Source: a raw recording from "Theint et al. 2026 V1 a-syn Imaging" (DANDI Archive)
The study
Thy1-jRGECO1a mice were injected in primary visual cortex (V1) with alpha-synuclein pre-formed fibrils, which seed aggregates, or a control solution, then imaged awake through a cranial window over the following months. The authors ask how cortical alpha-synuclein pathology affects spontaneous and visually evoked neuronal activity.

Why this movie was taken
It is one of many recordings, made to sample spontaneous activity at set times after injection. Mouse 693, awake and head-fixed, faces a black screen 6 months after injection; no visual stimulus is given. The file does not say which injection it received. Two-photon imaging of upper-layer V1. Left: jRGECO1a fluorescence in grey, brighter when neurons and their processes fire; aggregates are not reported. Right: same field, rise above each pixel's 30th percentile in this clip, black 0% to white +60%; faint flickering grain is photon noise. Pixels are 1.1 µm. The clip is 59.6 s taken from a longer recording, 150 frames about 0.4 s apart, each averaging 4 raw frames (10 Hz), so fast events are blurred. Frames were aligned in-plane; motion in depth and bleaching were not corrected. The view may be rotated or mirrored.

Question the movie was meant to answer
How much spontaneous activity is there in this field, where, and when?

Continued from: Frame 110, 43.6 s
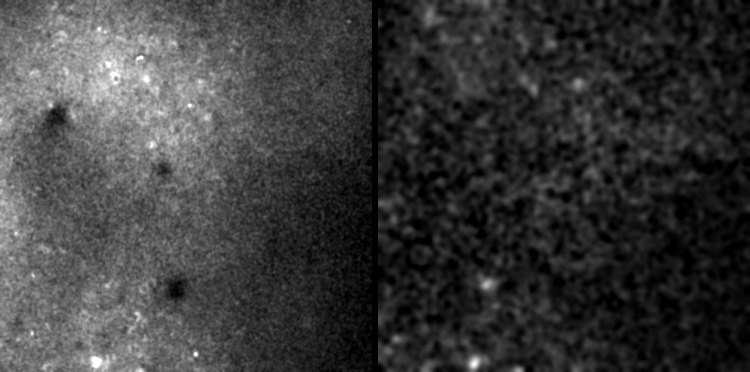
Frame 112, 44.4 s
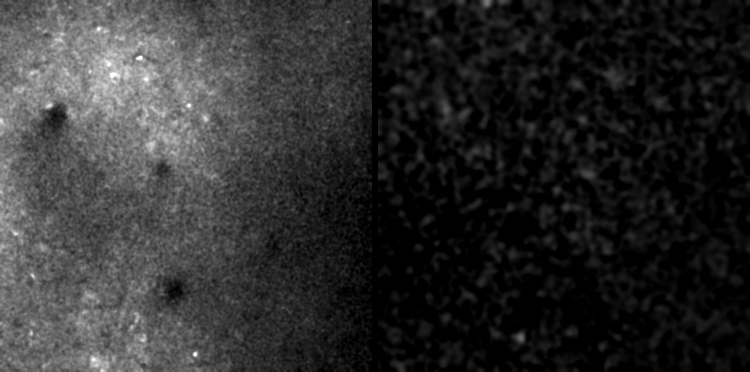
The broad neuropil rise ends in two steps, and the field returns to baseline. At 44.0 s the lower patch has already dropped to 2–3% above its usual level, while the brighter patch and upper dim side stay about 8% up. By 44.4 s all regions are within 2% of baseline. Shared input withdrawing from the lower patch first would give this order, and that region has also risen and fallen separately before. The puncta do not change, so a plane tilting away is not needed.

The lower-edge cell falls from about 25% to 16% at 44.0 s and to near nothing by 44.4 s, a gradual fade that supports its having fired. The neuron at the dim-side margin of the brighter patch strengthens from about 25% at 43.6 s to 30% at 44.0 s, although its surroundings hardly change, then is almost gone, as this fast sensor allows [PMC6181368]. It is probably the same cell that fired at 21.6 and 40.0 s. Only a weak spot near the lower edge stands out by 44.4 s, so the network is again sparse.

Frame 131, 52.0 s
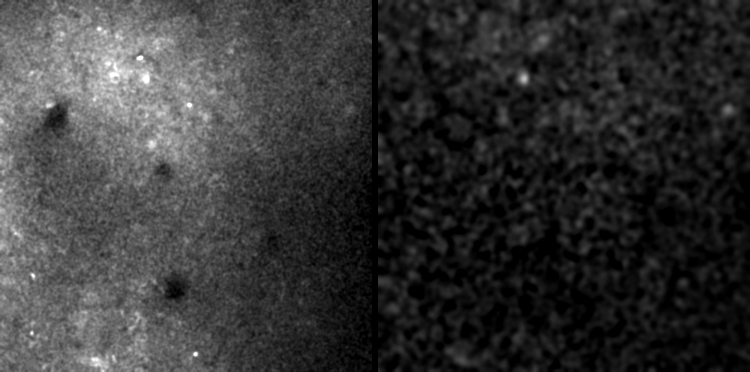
The network stays sparse, with different single cells firing in turn. The strongest comes first: a lower-patch cell near the left edge stands about 50% above its surroundings at 45.2 s, is dimmer at 45.6 s and then gone. The field is quiet at 46.8 s. The repeatedly active brighter-patch neuron fires at 47.2 s together with a cell on the dim side of the patch. At 48.0 s the close neighbour of the central-vessel neuron brightens alone and is weaker at 48.4 s. Several weak spots appear at 49.6 s, the clearest in the lower patch, and a loose group follows near the lower vessel at 50.8 s. By 52.0 s the brighter-patch neuron is strongest again. Signals that last one or two samples fit brief bursts with this sensor.

The neuropil of the two patches moves partly independently. The lower patch sinks about 5% at 48.0 s while the brighter patch is at baseline; at 49.6 s the brighter patch is 8% down while the lower patch is 2% up. At 51.6 s the lower patch rises about 7% before the brighter patch and dim side rise 5–7% at 52.0 s. The puncta stay steady at 48.0–49.6 s, so separate regional inputs explain this better than a tilting plane.

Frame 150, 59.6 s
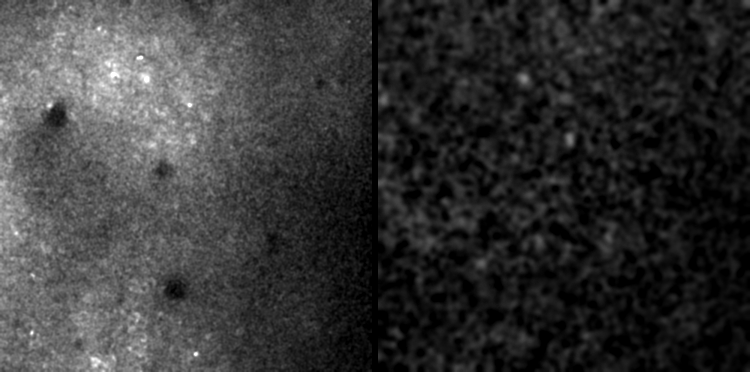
The network ends the clip sparse, with two cells supplying most of the visible events. The brighter-patch neuron fades after 52.4 s, fires again at 56.0 s and reappears weakly at 59.6 s, continuing its brief pulses. A cell in the lower patch near the lower vessel is moderate at 53.2 s, strongest at 54.0–54.4 s at about 40%, and weak at 57.2 s. It lies where a neuron fired at 7.6 and 33.2–33.6 s, so it is probably the same cell.

The two seem to take turns, but over the whole minute their signals are essentially uncorrelated, so the alternation is what two independently firing cells would show by chance. The lower cell's peak comes while nearly all other tissue is a few per cent below baseline, which also favours separate spiking.

By 59.6 s the neuropil is 2–5% above its usual level across the field, a weak shared rise. A small dark profile, perhaps a vessel, appears on the dim side in this last sample only, so a slight movement is possible here. Over the minute, brief single-cell signals were interrupted by two phases of widespread coactivation, at 18–25.6 and 39.2–42 s.

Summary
Thy1-driven jRGECO1a reports calcium entering mainly excitatory V1 neurons as they spike, while neuropil blends signals from many dendrites and axons. With a black screen, firing should reflect recurrent, thalamic and arousal-related input. For most of the minute fewer than one soma stood out per 0.4 s sample, different cells firing in turn. Two active phases, at 18.0–25.6 and 39.2–42.0 s, raised this to about four, with up to eight at 24.0 s and eleven at 41.6 s. Within them neuropil rose in waves, by about 23% in the brighter patch at 24.0 s and 16% at 40.0 s, and sank below baseline between and after them, most deeply at 43.2 s. A neuron beside the small central vessel burst at 22.4, 24.4 and 39.2–40.0 s, then stayed raised until 41.6 s. The lower patch also rose alone at 1.6 and 31.2 s. Calcium-insensitive puncta mostly stayed within 10% of their brightness and did not follow the neuropil, so depth motion was small. Fades within one sample are expected, because half-decay in Thy1-jRGECO1a lines is 110–180 ms [PMC6181368].

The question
How much: about 0.8 detectable active somata per sample outside the active phases and 4.1 within them, so firing was sparse but strongly clustered in time. These are minimum counts, because averaging, the threshold and the dim side hide weak events. Where: scattered across both patches, the dim side and the field edges, with the strongest signals beside the central vessel and the largest neuropil rises in the brighter patch. When: single-cell events throughout; coactivation at 18.0–18.4, 20.4, 24.0, 39.2–40.0 and 41.6 s, plus the local lower-patch events. Sampling at 0.4 s shows coactivation but not millisecond synchrony. Body state was not recorded, and one mouse of unknown treatment cannot show an effect of alpha-synuclein.

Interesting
1. The two active phases recruit overlapping cells. Eight neurons, including the central-vessel, dim-side and patch-margin cells, are active in both and seldom or never outside. They could form a recurrently connected group or share a state-dependent input. Arousal depolarises and then hyperpolarises V1 [PMC5883328], which resembles the rise and later trough, but excitatory V1 cells were largely unresponsive to locomotion in darkness [PMC5030095]. Confidence: moderate for recurrence, low for arousal. Test: record running and pupil size, and ask whether the same cells join later phases in the full recording.

2. One brighter-patch neuron does the opposite. It pulses every few seconds outside the active phases (5.2, 8.4, 10.8, 25.6, 30.4, 47.2, 52.0, 56.0 s) and is on average about 10% lower within them. It may be inhibited by the population state, although a slight shift in focus could also dim it. Confidence: low to moderate. Test: follow it across the full recording with a calcium-insensitive cell fill.

3. The lower patch's neuropil follows its own course: its correlation with the brighter patch is about 0.5, against 0.8–0.95 for the central and dim regions. It may receive partly separate axons, such as from another retinotopic or higher-area source. Confidence: moderate for independence, low for the cause. Test: widefield imaging over the same window, with retinotopic mapping.

